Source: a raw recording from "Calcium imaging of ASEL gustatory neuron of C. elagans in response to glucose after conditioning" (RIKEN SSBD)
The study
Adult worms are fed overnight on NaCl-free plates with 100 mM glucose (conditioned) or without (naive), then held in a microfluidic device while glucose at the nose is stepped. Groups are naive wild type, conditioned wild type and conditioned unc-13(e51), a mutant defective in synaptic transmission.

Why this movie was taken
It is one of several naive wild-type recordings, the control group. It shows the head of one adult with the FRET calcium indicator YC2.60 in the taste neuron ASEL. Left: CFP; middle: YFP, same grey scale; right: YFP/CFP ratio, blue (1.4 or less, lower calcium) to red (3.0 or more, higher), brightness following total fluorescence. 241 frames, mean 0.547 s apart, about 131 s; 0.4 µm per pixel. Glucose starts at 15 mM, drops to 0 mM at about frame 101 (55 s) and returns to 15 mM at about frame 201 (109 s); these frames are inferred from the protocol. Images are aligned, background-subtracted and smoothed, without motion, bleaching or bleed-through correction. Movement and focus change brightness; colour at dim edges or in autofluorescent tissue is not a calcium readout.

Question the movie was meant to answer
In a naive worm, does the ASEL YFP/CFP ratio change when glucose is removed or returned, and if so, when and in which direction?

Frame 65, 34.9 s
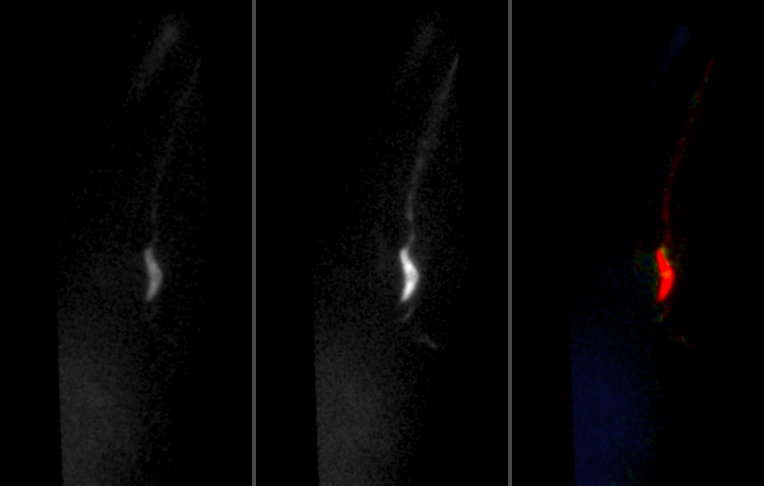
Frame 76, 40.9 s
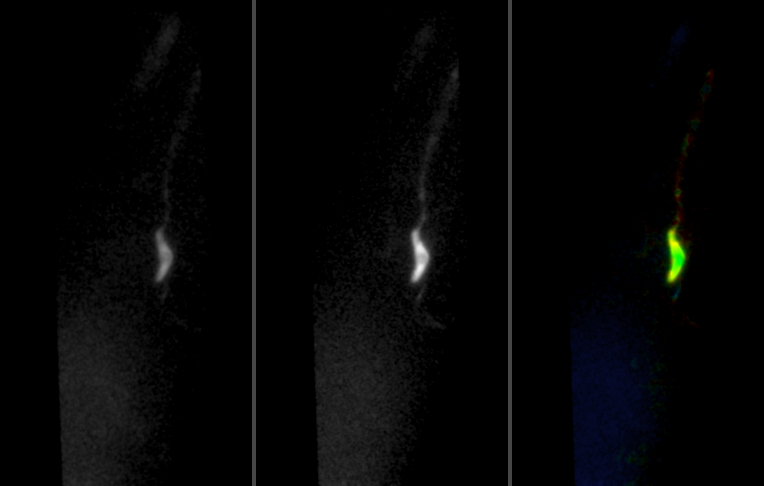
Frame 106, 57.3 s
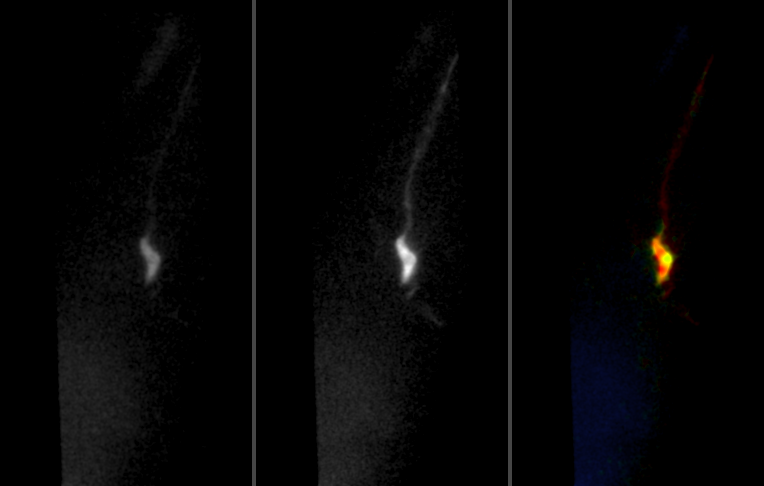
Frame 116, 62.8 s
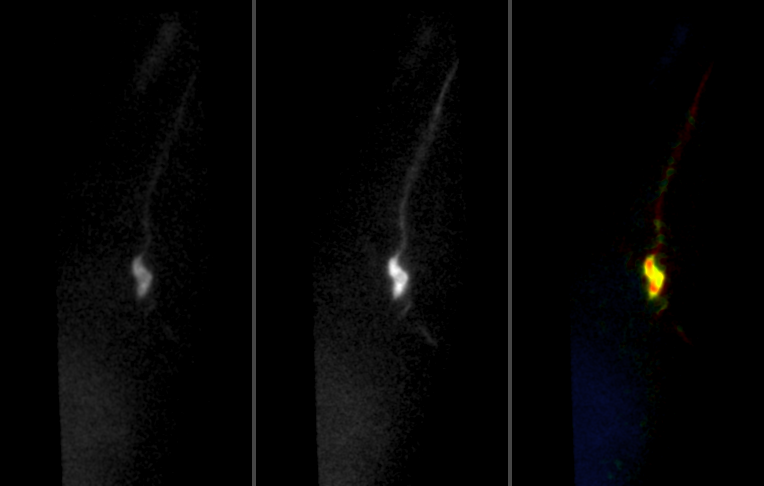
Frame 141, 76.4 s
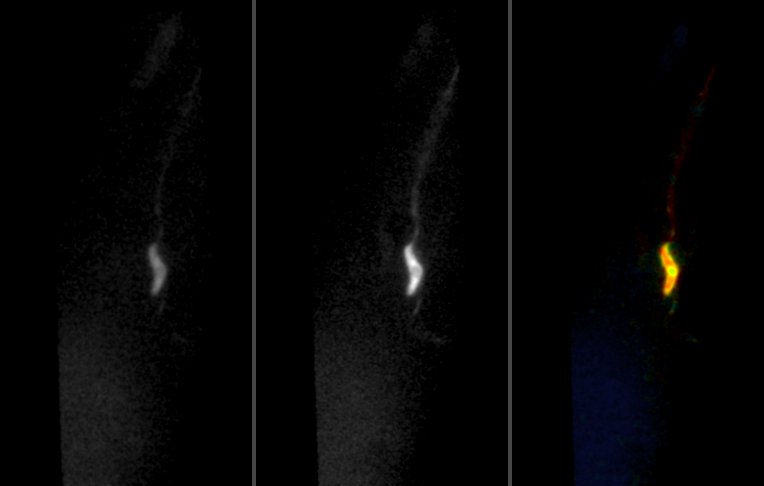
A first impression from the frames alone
Fast calcium rise within about one frame of the inferred glucose removal in a naive worm. Seen: the somatic ratio climbs from about 1.7 at 54.6 s to about 2.8 by 57 s. CFP dims while YFP brightens, the soma moves little, and the tissue behind stays low. ASEL is known mainly for responding to NaCl rises, so a strong off-type response to a sugar step with no conditioning is notable. The climb is several times faster than the earlier unscheduled rise (about 2 s against about 10 s), which suggests a synchronous drive rather than chance activity. The notes report the same timing in three other naive recordings. Inference: ASEL or a fast input senses glucose loss, osmolarity change or flow.

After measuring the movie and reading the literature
Taste neuron calcium jumps when glucose is removed
In a worm never trained on glucose, calcium in the taste neuron ASEL climbs within about two seconds of the expected glucose removal, as in three of three other untrained worms checked and as the study's own paper already reports; whether glucose itself, rather than some other effect of the switch, is the cause cannot be tested in these movies.

Two tests the interpretation needs cannot be run: a mock switch, and a switch that changes glycerol without glucose. There is also no dye trace, so the switch frame is inferred. What follows shows timing and not cause.

The calcium rise is real. In the grey panels the YFP/CFP ratio of the ASEL cell body is 1.78 at frame 101, 1.95 at 102 and 2.78 at 105. CFP falls 26% while YFP rises 20%, as FRET requires. The value does not depend on the outline, almost no pixels are clipped, the cell body moves only about 4 px and the tissue ratio moves slightly the other way. The files are aligned, background-subtracted and smoothed in space, frame by frame. That could blur a ratio but not create a step at one frame in opposite directions in two channels, and no averaging over animals or time is stated. Uncorrected bleed-through would bias its size.

The rise repeats in time. The fastest climb of the movie begins at frame 101 or 102 in 4 of 4 naive movies and in 1 of 1 unc-13, but not in 1 of 1 conditioned wild type, which moves out of focus. Chance does not align five animals.

Several measurements do not fit neatly. This cell rose higher on its own, 3.11 at constant glucose, than after the switch, and some unscheduled rises are nearly as steep, so the first reader's argument from speed is weak. Naive 7 begins to rise a frame early. At the return switch 3 of 4 naive movies show a small rise before the fall, which would suit a disturbance by the switch, and the fall, though steeper in 5 of 5 than before it, is not the largest in most movies.

The source paper, PMC10503759, reports this response: ASEL activity increases when glucose decreases, in 14 naive, 13 conditioned and 12 unc-13 animals, stays high until glucose returns, and is absent from ASER (the S2 legend covers conditioned ASER). By its captions Fig 2C and 2D plot it. Buffers were set to 350 mOsm with glycerol, which answers net osmolarity but leaves a possible glycerol rise. Synaptic input is disfavoured by unc-13; the authors leave peptide input open.

The observation is confirmed and its lock to the switch supported in naive worms. That ASEL responds to glucose itself is the paper's reading and the likeliest, about 85%, but untested here. Nothing new is left except single-animal timing and unscheduled rises in a few cells.

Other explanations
1. Unscheduled activity at the right moment. For: this cell rose to 3.11 at frames 64-70; naive 12 and conditionWT_3 also have such rises. Against: shared onset in 5 of 6 movies. Under 2%.
2. Motion, focus, bleaching, saturation or processing. Against: opposite channel changes, 4 px centroid shift, mask independence, movement uncorrelated with ratio (r = -0.06; computed from brightest-point positions, so a weak test), at most 4 clipped pixels, repeats. Under 2%.
3. Flow or pressure at the switch. For: no mock switch; small rises at the return switch in 3 of 4 naive movies. Against: those are 0.1-0.25 while the removal rise is 0.9-2.1; the signal outlasts the switch; the paper saw no ASER response, but its S2 legend covers glucose-conditioned ASER only. About 6%.
4. Rise in glycerol, if glycerol replaced the missing 15 mM glucose. Not excluded; about 5%. Net osmolarity change: under 2% given the 350 mOsm adjustment.
5. Input from another glucose sensor. Fast synaptic input is disfavoured by unc-13 (1 of 1 here, n = 12 in the paper). Peptide input is open. This changes the route and not the observation.

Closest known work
PMC10503759 (opened): same neuron, indicator, protocol, groups and result, very probably including this recording; left over is only single-animal onset timing and the pre-switch rises. PMC6401061 (opened, passages): all-or-none ASEL depolarisation to NaCl increases through TAX-2/TAX-4 and EGL-19; same neuron, opposite direction, salt, voltage. PMC8429449 (opened, passages): ASEL calcium transients to NaCl increases with Yellow Cameleon, glycerol-set osmolarity; no glucose passage returned. PMC7834019 (opened, passages): ASER side of salt chemotaxis; no glucose passage returned.

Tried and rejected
Saturation, splices, motion, mask choice and tissue background were tested and rejected as causes. Speed as evidence of a stimulus was rejected: unscheduled rises in naive 12 and conditionWT_3 climb about 0.7 in 4 frames. My earlier statement that ratio simply falls at the return, with no second rise, was wrong for 3 of 4 naive movies and is withdrawn; so is the 16 px soma movement. ConditionWT_3 moves (65 px centroid shift at 101-105) and defocuses, so its failure to lock is not a clean negative, but it is counted. The dendrite measure failed in naive 14 and was noisy in naive 12. ConditionWT_5 and 7 were not opened (limit of five). Not run because impossible here: mock, glycerol, dye and mutant tests.

